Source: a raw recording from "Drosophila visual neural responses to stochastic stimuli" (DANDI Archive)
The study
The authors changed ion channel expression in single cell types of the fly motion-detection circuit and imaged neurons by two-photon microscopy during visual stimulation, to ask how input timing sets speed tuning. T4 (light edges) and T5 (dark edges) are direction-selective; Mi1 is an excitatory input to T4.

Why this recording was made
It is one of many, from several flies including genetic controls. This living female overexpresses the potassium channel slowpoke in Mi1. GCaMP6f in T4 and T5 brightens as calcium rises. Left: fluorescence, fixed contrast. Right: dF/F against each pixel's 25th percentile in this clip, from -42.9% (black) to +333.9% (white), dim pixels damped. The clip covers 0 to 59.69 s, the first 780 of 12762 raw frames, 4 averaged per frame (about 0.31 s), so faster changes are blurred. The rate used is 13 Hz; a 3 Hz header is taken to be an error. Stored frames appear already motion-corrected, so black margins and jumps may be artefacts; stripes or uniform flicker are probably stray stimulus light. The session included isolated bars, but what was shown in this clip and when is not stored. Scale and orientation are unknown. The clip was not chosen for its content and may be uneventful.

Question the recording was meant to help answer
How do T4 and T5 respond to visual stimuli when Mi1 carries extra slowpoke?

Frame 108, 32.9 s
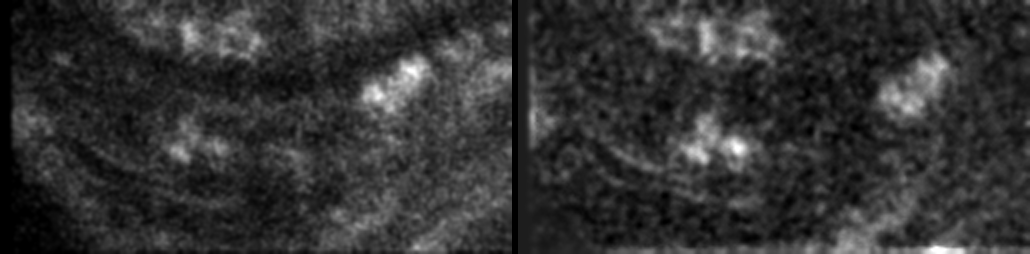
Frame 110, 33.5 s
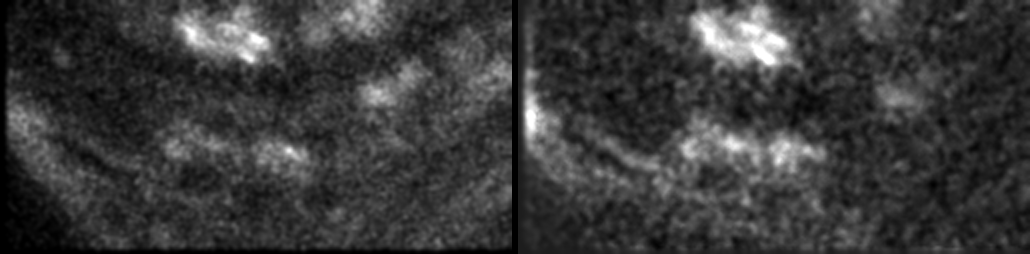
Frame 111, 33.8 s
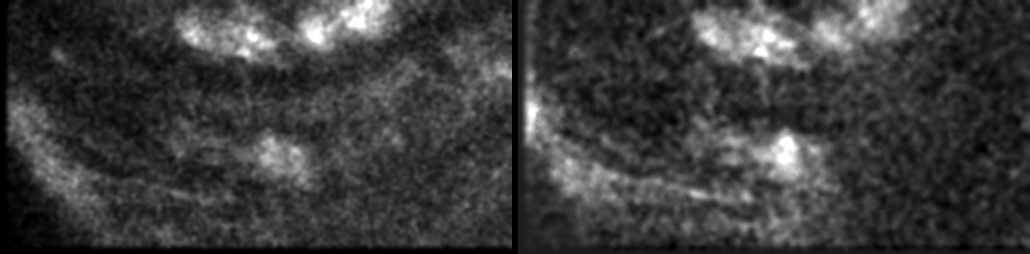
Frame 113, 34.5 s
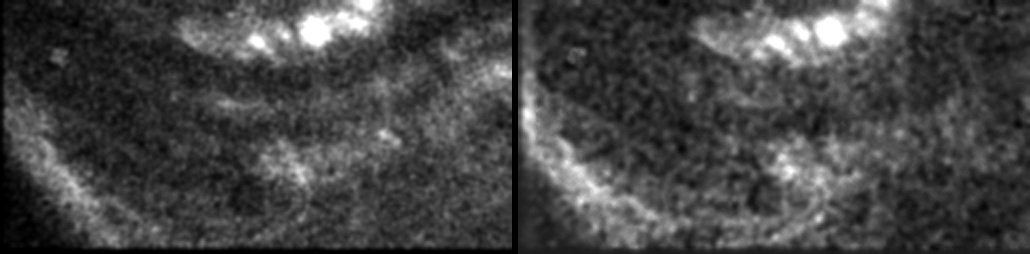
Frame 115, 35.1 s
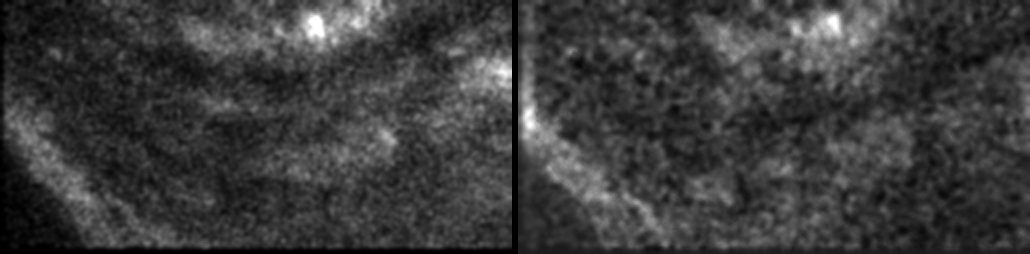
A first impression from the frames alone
The edge band may carry its own travelling activity, matched to thin processes and lower clusters, like a dendrite-to-axon-to-terminal chain. Seen: at 32.9 to 33.5 s the raised part of the edge band is at its upper end. By 34.5 to 35.1 s the rise extends far along the edge toward the lower end. The same shift appears from 57.2 to 57.8 s (upper end) to 59.1 to 59.7 s (lower end). Over 32.9, 33.8 and 34.5 s the visible thin curved process is also a progressively lower one, each running from the edge side toward the lower neuropil, while the active lower cluster steps inward. The earlier notes treated the band's peak as fixed and the processes as possible focus changes. Inference: parallel axons may light in turn, linking a retinotopic sheet of dendrites (perhaps T4 dendrites in proximal medulla) to terminals in the lower neuropil. If so, one plane would show input and output compartments of the same cells, and their relative timing could be measured. A registration stripe at the field border partly overlaps the upper end, so the sweep is not secure.

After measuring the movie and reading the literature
A wave of light along fly vision cells
In one fly's motion-vision centre, in two of three bright events, a calcium signal swept along a band at the tissue edge while nearby fibres and clusters also lit one after another, most likely because something on the screen moved across a known map of visual space.

T4 and T5 are the fly's first direction-selective neurons. T4 dendrites lie in the deepest medulla layer, their neurites cross the second optic chiasm, and their terminals lie in the lobula plate, with order kept (published anatomy). The first reader proposed that the edge band, thin processes and lower clusters are these compartments lighting in turn.

What could not be tested comes first. There is no stimulus log, T4-only label, scale or tracing of a cell from band to terminal. A test of whether each band segment pairs with the same cluster in both events was run and does not support pairing: the 11 px agreement is what a synchronous band would also give.

The sweep itself holds in 2 of 3 events in this fly. With the contaminated border excluded, band half-rise moves from 33.35 to 34.22 s, and from 58.1 to 59.4 s. In both events the band, lower clusters and fibres are ordered beyond a synchronous rise plus their own noise, also without frame 194. By half-rise the second event's fibre order is only suggestive (rho 0.48). The 10-12 s event shows no sweep in any of the three.

Could processing have made it? Registration did not: unregistered data give the same E2 order. Four-frame averaging blurs timing but cannot create an order over several frames. The image is a single plane, so cells passing in and out of it can mimic or hide continuity. The border stripe is artefactual and was masked. Small lateral sliding of the band could not be excluded, as that measurement was too noisy. The clip cuts the second event, and it is an excerpt of 780 of 12762 raw frames, so three events are few.

A moving stimulus crossing a retinotopic map is the best explanation, by inference. All five other flies show ordered activity across the field in the same epoch and similar peak times, although one heavily moving control correlates poorly. Three of these are controls, and one shows a lit edge band with successive fibres, so slowpoke is not needed. The band sweep has not been repeated in another fly, because the field edge cuts the band. The main movie's left clusters run opposite to the order in the other flies; the reason is untested.

The chain in the same cells is weaker. Clusters respond with little in the band at frames 78-90, the top arc does at 150-162, and the band responds with little in the clusters at 162-168. Many terminals must be fed by T5 or by cells out of the plane.

The source paper could not be opened. The nearest opened papers give the chiasm anatomy and topographic terminals. What may be new is only the joint view in one plane.

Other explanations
1. Motion, focus or border artefact, about 0.06. For: the border stripe is real, and the edge-slide test was too noisy to exclude small slides. Against: the sweep survives masking, works without registration and without frame 194, and fibres do not track shift in quiet frames.

2. Stray stimulus light, about 0.02. Against: signal is confined to structures and decays over several frames.

3. Internally generated wave, about 0.03. Against: common event times in several flies.

4. Sub-case of the main explanation, not excluded: band and clusters belong to different cells sharing one stimulus. For: dissociations, uninformative map. Against: fibres lying between them also light in order. Continuity within the same cells for at least some fibres: about 0.5.

5. Effect of slowpoke in Mi1, about 0.03. Against: ordered activation in 3 of 3 controls and the fibre motif in 1 of 3. No measurement here compares genotypes.

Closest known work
Nearest for structure: PMC6797552 (opened, passages only), electron-microscopy reconstruction of the second optic chiasm. Same: T4 neurites run in bundles from M10; medulla to lobula plate order is kept. Differs: anatomy, no activity.

Nearest for activity: PMC5047565 (opened, passages only), two-photon GCaMP of T4/T5 terminals as topographic maps. Same: cells and method. Differs: terminals only, no band-fibre-terminal sweep in passages read.

PMC5582866 (opened, passages only): T4/T5 directional tuning by calcium imaging; differs, no population sweep in passages read.

PMC7069908 (opened, passages only): review of T4/T5 and retinotopic CT1 terminals; differs, no simultaneous compartments in passages read.

Left as new: only seeing the band, fibres and clusters light in order in one plane, in one fly, twice. Earlier separate imaging of T4 and T5 dendrites is recalled, not tested.

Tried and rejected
- Band-to-cluster map as evidence of matched pairing: withdrawn. The 11 px agreement is inside the null.
- First kymograph including the border (rho 0.98): discarded, border drift.
- E1 as a third repeat: no sweep in band, clusters or fibres.
- Top-arc map: inconsistent between events (rho -0.36).
- Speed ratio between events: not claimed; E3 is cut off and slopes disagree.
- Lateral edge tracking: too noisy to decide.
- Exact synchrony across flies: rec_15982704 prefers lag -41 with main.
- Input-to-output latency: not resolvable at 0.31 s.
- First decoding script failed.

